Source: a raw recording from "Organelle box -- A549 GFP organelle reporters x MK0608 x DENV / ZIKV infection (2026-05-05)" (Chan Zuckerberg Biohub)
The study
Live A549 human lung adenocarcinoma cells carrying one GFP organelle marker and one mCherry virus reporter are imaged every 6 h by spinning-disk confocal, uninfected or infected with dengue (DENV) or Zika virus, with MK-0608 (an inhibitor of viral genome replication) or its solvent DMSO.

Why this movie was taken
It is one of 16 fields of well D3, uninfected with 30 µM MK-0608; the vehicle control is well D2. Four panels of one field: top left, GFP-G3BP1 (stress granule marker); top right, label-free phase, one plane; bottom left, mCherry pAL40 (DENV infection sensor; from general knowledge, such sensors are anchored in the endoplasmic reticulum and enter the nucleus when cut by viral protease); bottom right, merge, GFP green, mCherry magenta. Four frames, 0, 6, 12 and 18 h after the first; 0.353 µm per pixel. GFP is a maximum projection that may miss part of the cell depth. Gamma 0.7, and bright parts can saturate; no bleaching, drift or focus correction. Cells can move, divide or detach unseen between frames. The field was not chosen for its content, and fields of one well may overlap.

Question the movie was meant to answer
Without virus but with MK-0608, how do G3BP1, the sensor and the cells look over 18 h, and does anything change?

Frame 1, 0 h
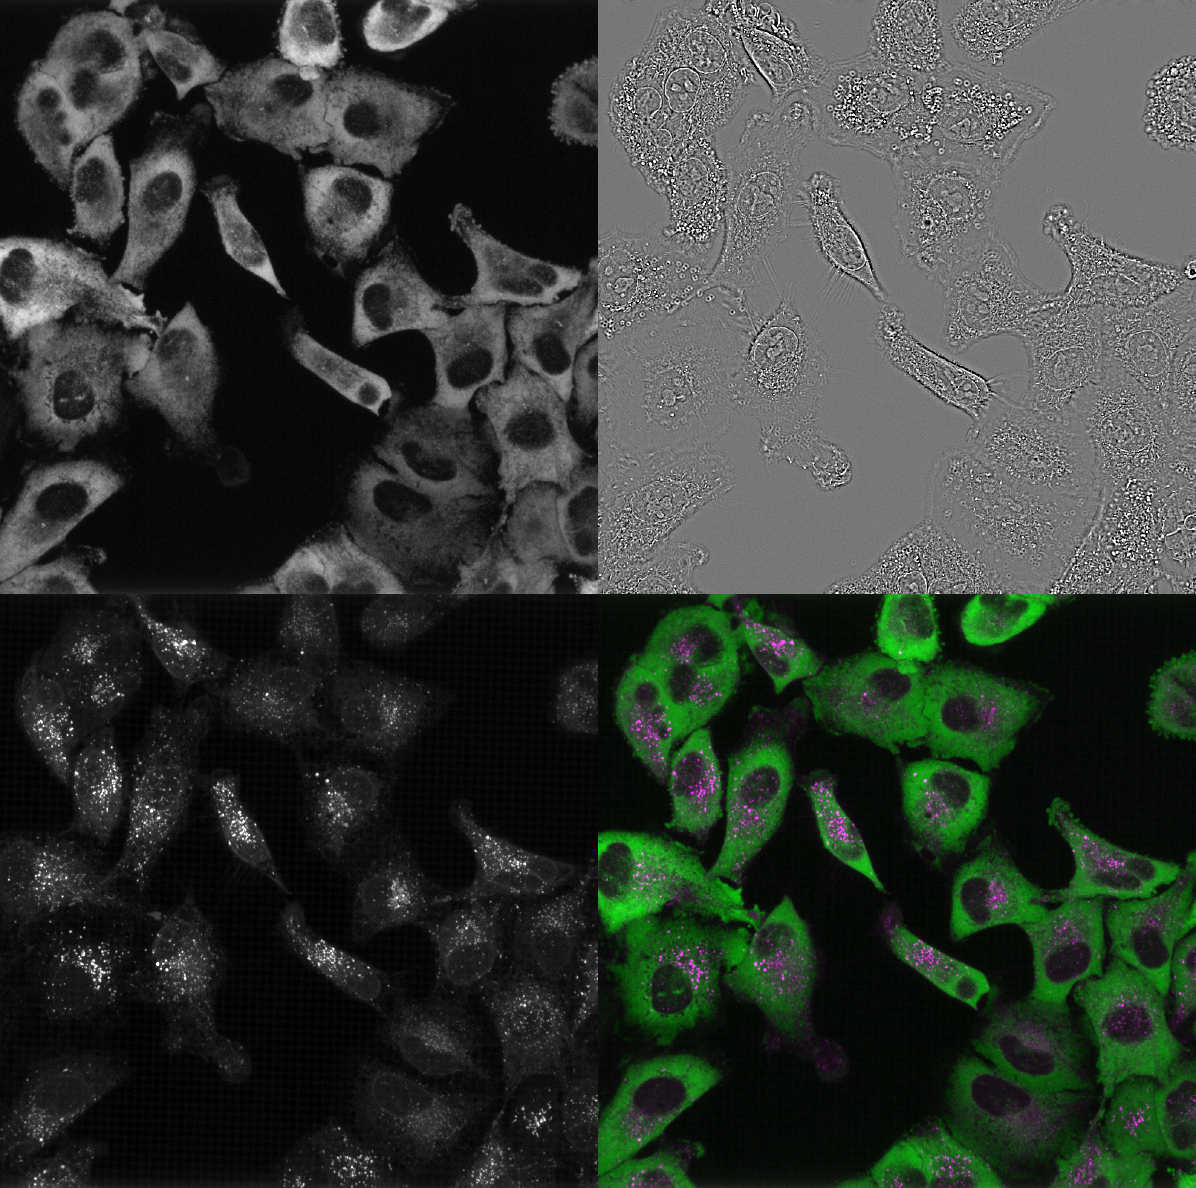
These A549 cells are uninfected, so MK-0608 has no viral polymerase to block. This adenosine analogue stops flavivirus RNA synthesis, and the well asks whether the drug alone stresses cells or trips the sensor. G3BP1 is an RNA-binding protein, normally dispersed in the cytosol. When stress stalls translation, it condenses with released mRNA into stress granules within minutes to an hour, so 6 h sampling could miss a brief episode. The sensor should stay on ER membranes, with mCherry entering the nucleus only after viral protease cuts it.

At the start the cells show no sign of a stress granule response: G3BP1 fills the cytoplasm smoothly and leaves nearly all nuclei dark, apart from a few isolated specks, and its level varies between cells, probably from uneven expression. Some cells already have lobed or multiple nuclei. The sensor appears uncut: mCherry over nuclei is faint and generally no stronger than in the cytoplasm around them, and nuclear rims in some cells fit ER anchoring. Its brightest signal is in puncta clustered beside nuclei. These mostly do not coincide with G3BP1 foci and are probably lysosomes, where mCherry is known to stay fluorescent (PMC3931630), though sensor aggregates are possible.

The cells are subconfluent and adherent. Some are broad and flat; two slender ones trailing fine retraction fibres look motile. Many carry refractile granules, perhaps lipid droplets or other vesicles. Whether any of this reflects the drug needs the DMSO well.

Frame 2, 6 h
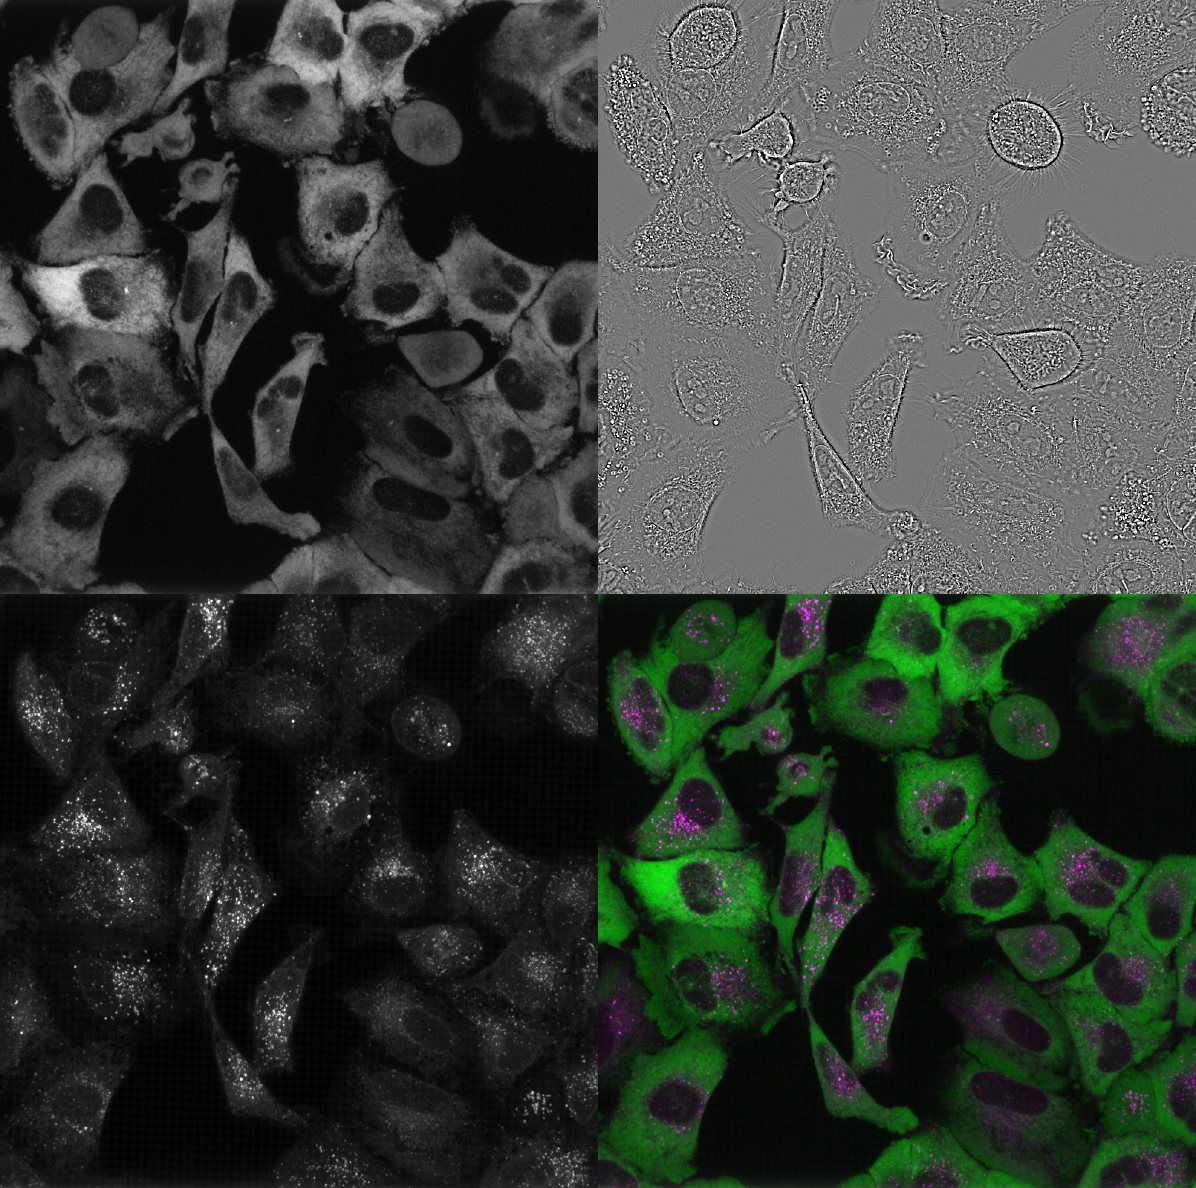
The cells are cycling and migrating, and some are in mitosis, so 30 µM MK-0608 has not blocked mitotic entry here. In two rounded cells G3BP1 no longer outlines a dark nucleus but spreads through the cell, as expected once the nuclear envelope breaks down. In one, a narrow bar that excludes G3BP1 crosses the middle, probably chromosomes aligned at metaphase. The other, ringed by retraction fibres that keep it tethered, has a streaky G3BP1-poor middle without a clean bar, perhaps an earlier or tilted stage. A third, more angular cell only dims gradually toward its centre, so it may be entering or leaving mitosis or may simply have contracted. Two small neighbouring cells with blebby edges and G3BP1-poor centres are probably daughters respreading after division, though blebbing from damage is possible. Vehicle-treated fields can also hold two or more rounded cells at once, so this number need not mean mitotic delay.

No stress granules are evident, even in the rounded cells. In the cell with the bar, the sensor is weakest around the chromosomes, as expected for ER membrane kept out of the spindle region; the other rounded cell shows no such clear core. In flat cells it stays punctate and does not build up in nuclei. Slender cells have moved and rearranged. Refractile granules look less prominent, but focus in a single phase plane could explain that.

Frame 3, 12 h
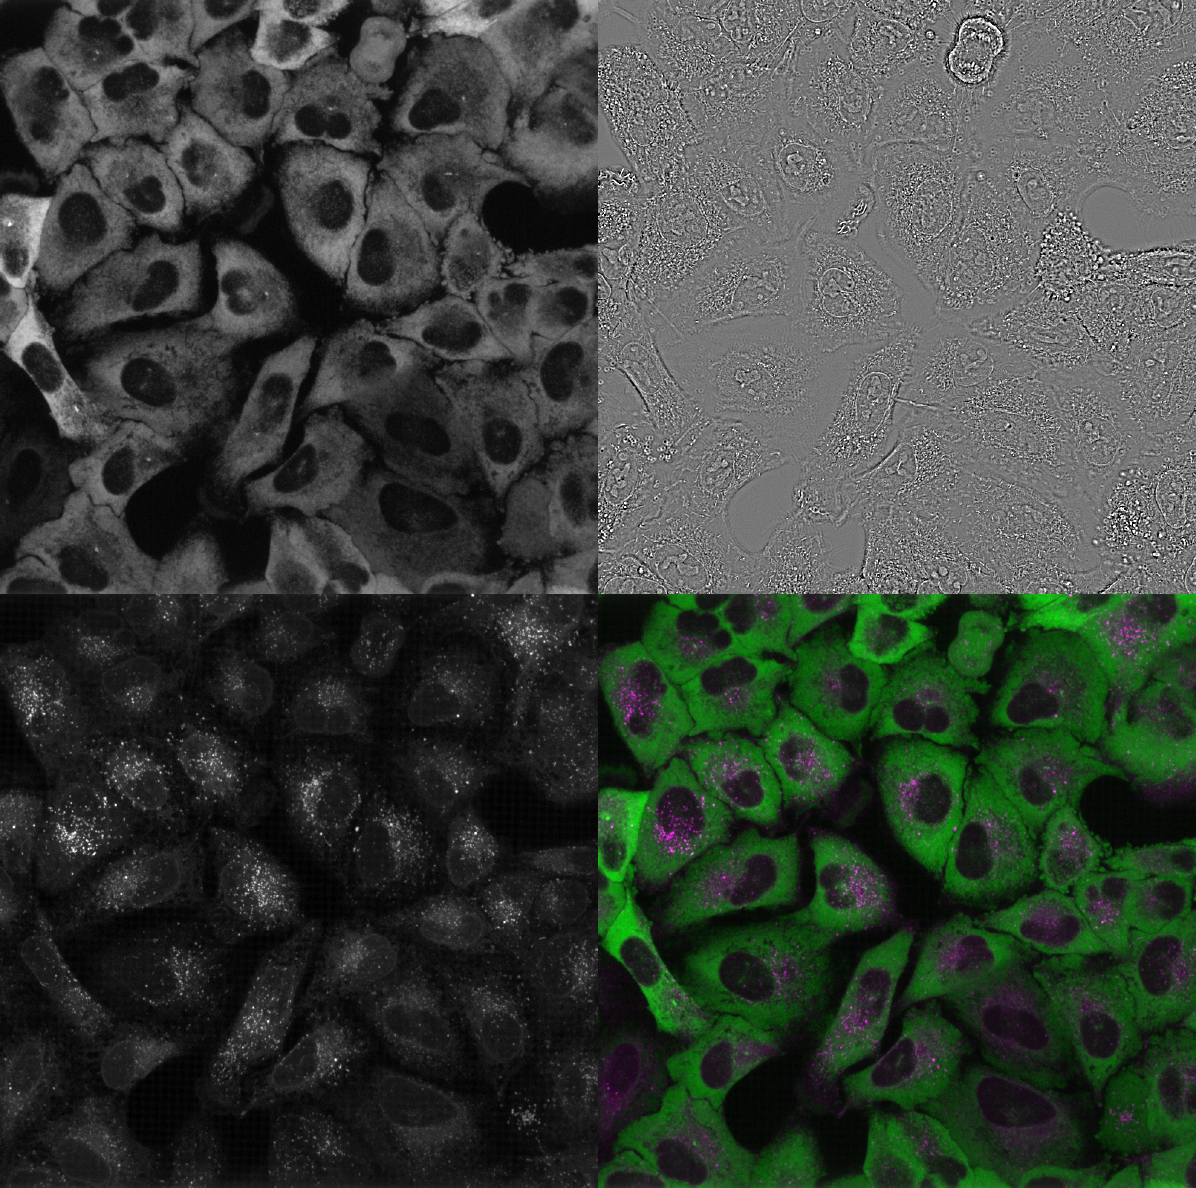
The A549 population is still dividing and spreading into a more continuous sheet, with G3BP1-positive cells now covering about 83% of the field, up from 68% at 6 h. This argues against general toxicity or a lasting mitotic block from the drug. One rounded cell is pinched at its waist and holds two G3BP1-poor bands about 12 µm apart, one in each lobe, with G3BP1 bright between them: its chromosomes have probably separated and cytokinesis is under way. The rounded cells and the angular cell seen at 6 h are no longer evident, and more flat cells with dark nuclei occupy the former gaps. The rounded ones probably divided and respread, weakening the idea of mitotic delay, though cells may also have migrated in. Several cells have paired or lobed nuclei, but some did at 0 and 6 h too, and vehicle-treated cells show them, so this is not clearly a drug effect.

G3BP1 remains mostly diffuse. Small isolated foci, in the brighter cells at one edge and singly beside nuclei elsewhere, are too sparse to call a stress granule response and resemble the specks of earlier frames. The sensor still marks nuclear rims without building up in nuclei, so there is no sign of cleavage. Its puncta are finer and dimmer in many cells while its diffuse signal has hardly changed, which fits dilution by division or altered turnover better than uniform bleaching; focus could also contribute.

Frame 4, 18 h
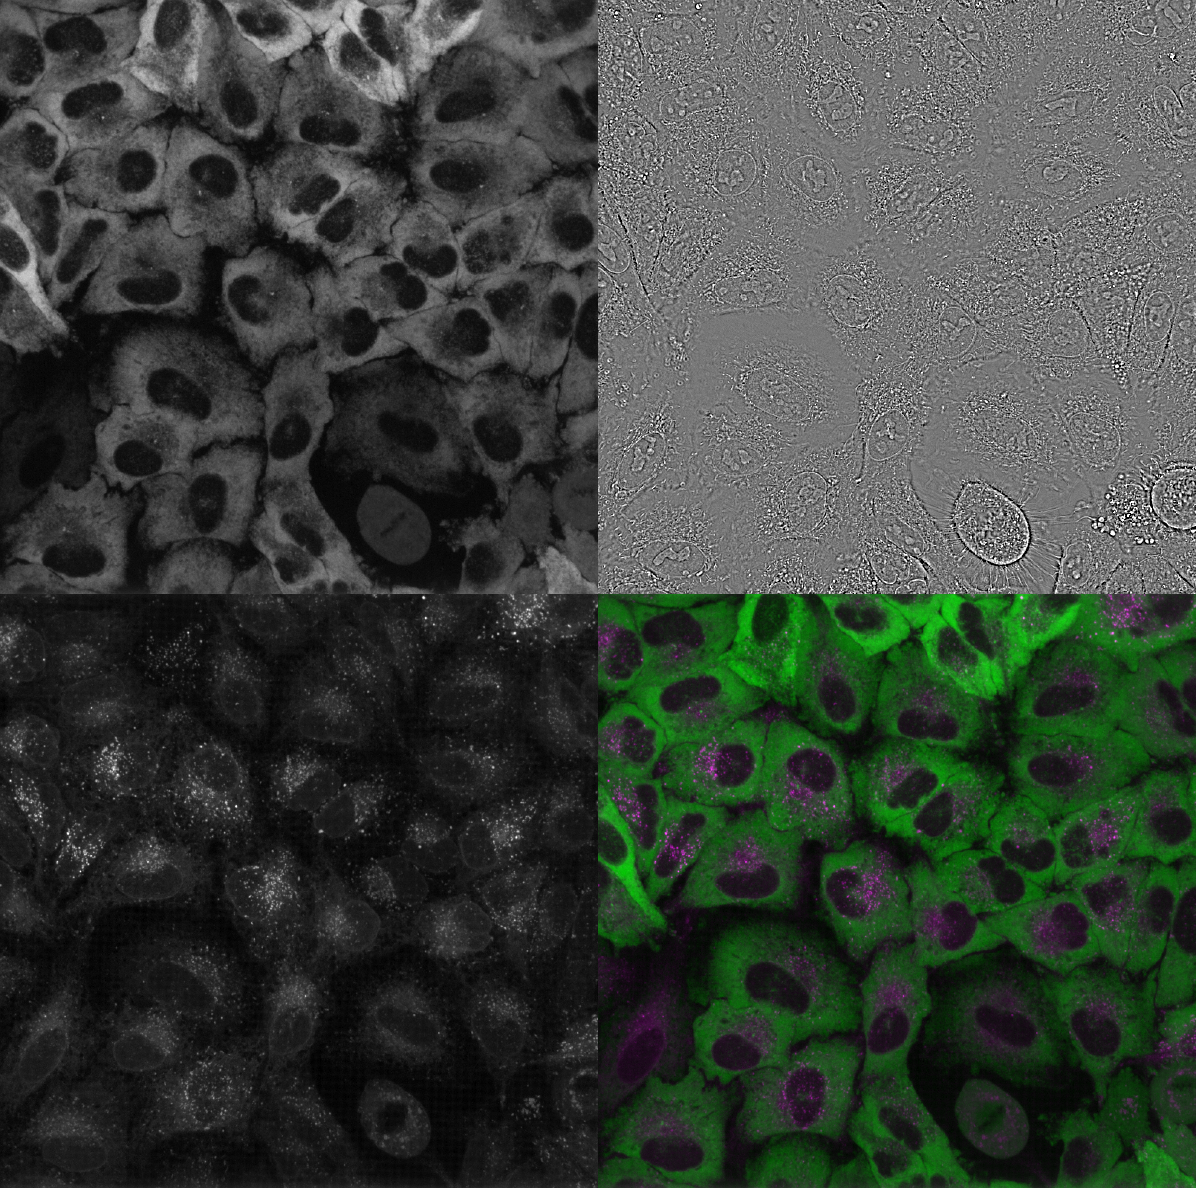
The A549 cells are still cycling at 18 h. One rounded cell, tethered by retraction fibres, is probably in metaphase: a narrow bar that excludes G3BP1 crosses its middle, as expected of aligned chromosomes. In the same cell the sensor surrounds a dark core. In human cells the spindle is known to lie in a zone free of ER (PMC10336565), whereas freely diffusing cleaved mCherry should enter it, so this supports a membrane-bound, uncut sensor. A second rounded cell, cut by the field edge, shows the same bar and sensor-free core and is probably in metaphase too. The vesicle-filled cell beside it is not newly damaged: a similar cell, with no dark nucleus and a tight clump of sensor puncta, has stayed in about this place since the first frame. It may be long unhealthy, or lie partly over or under neighbours.

Elsewhere cells have spread and met neighbours, closing much of the central gap. G3BP1 stays diffuse without clear stress granules. One cell's nucleus looks mCherry-rich mainly because its G3BP1 is low, as at 12 h; its nuclear mCherry is within the range of other nuclei. Perinuclear puncta persist but have continued to grow smaller and dimmer, while the diffuse sensor signal is steady.

Over 18 h, this well shows no obvious sustained stress or sensor activation. Vehicle-treated fields show the same filling-in, mitoses, lobed nuclei and fading puncta, so none of these need be due to MK-0608.

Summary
G3BP1 is a cytosolic RNA-binding protein that condenses into stress granules when translation stalls. The sensor should stay on ER membranes until viral protease frees its mCherry to enter nuclei. These uninfected A549 cells have neither viral protease nor viral polymerase, the target of MK-0608, so the movie tests the drug's effects on the host.

At 0 h the cells were subconfluent, with diffuse cytoplasmic G3BP1 and sensor mostly in perinuclear puncta, probably lysosomal. At 6 h two rounded cells were probably in mitosis, one with a metaphase-like bar, a third angular cell was uncertain, and two small neighbours were probably new daughters. At 12 h one cell was pinched, with separated G3BP1-poor bands that are probably its chromosomes. At 18 h two rounded cells were probably in metaphase. G3BP1-positive cells covered about 57, 68, 83 and 87% of the field in turn; division probably drove this filling, together with spreading and migration. G3BP1 remained largely diffuse and the sensor did not build up in interphase nuclei, while its puncta grew steadily finer and dimmer.

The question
Cell density, spreading and sensor puncta change; G3BP1 and the sensor's location do not visibly change. All four frames show diffuse G3BP1 without a clear stress granule response; isolated small foci occur throughout and are too sparse to count. Nuclear rims and steady, weak mCherry over nuclei argue against sensor cleavage, and the low-G3BP1 cell whose nucleus looks mCherry-rich at 12 and 18 h falls in the range of other nuclei. Dividing cells at 6, 12 and 18 h argue against a complete mitotic block or widespread toxicity. Three fields of DMSO well D2 show similar filling (from 51–71% to 89–98%), mitotic cells, diffuse G3BP1, nuclear mCherry and fading puncta, so no drug effect stands out. With one well per condition and frames every 6 h, brief granules or modest effects could be missed.

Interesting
1. Several cells have lobed or apparently paired nuclei, in DMSO fields too and already at 0 h here. These could reflect faulty division, nuclear deformation or ordinary A549 variation. Their presence is fairly certain, a drug effect unlikely but uncounted. DNA-labelled imaging every few minutes, with and without drug, would trace their origin.

2. The sensor shifts from coarse, bright puncta toward finer, dimmer ones: puncta per area of cells fall by about 40% over 18 h while the diffuse signal holds steady. DMSO fields also lose puncta per cell area, though by less in one, so the drug is probably not the cause. Less lysosomal accumulation as cells divide and spread is possible; uniform bleaching fits less well, and focus may contribute. My confidence is high in the shift and low in the cause. LAMP1 co-labelling and an 18 h field imaged only once would help.

3. In both probable metaphase cells at 18 h, the sensor-free core is wider than the bar that excludes G3BP1. Soluble G3BP1 may enter the spindle while membrane-bound sensor cannot, so mitotic cells could offer an extra cleavage readout. Confidence is moderate: some DMSO mitotic cells show a core, but it is narrower or unclear in others and in the 6 h cells. Imaging DNA and SEC61B with intact or protease-cleaved sensor would test it.

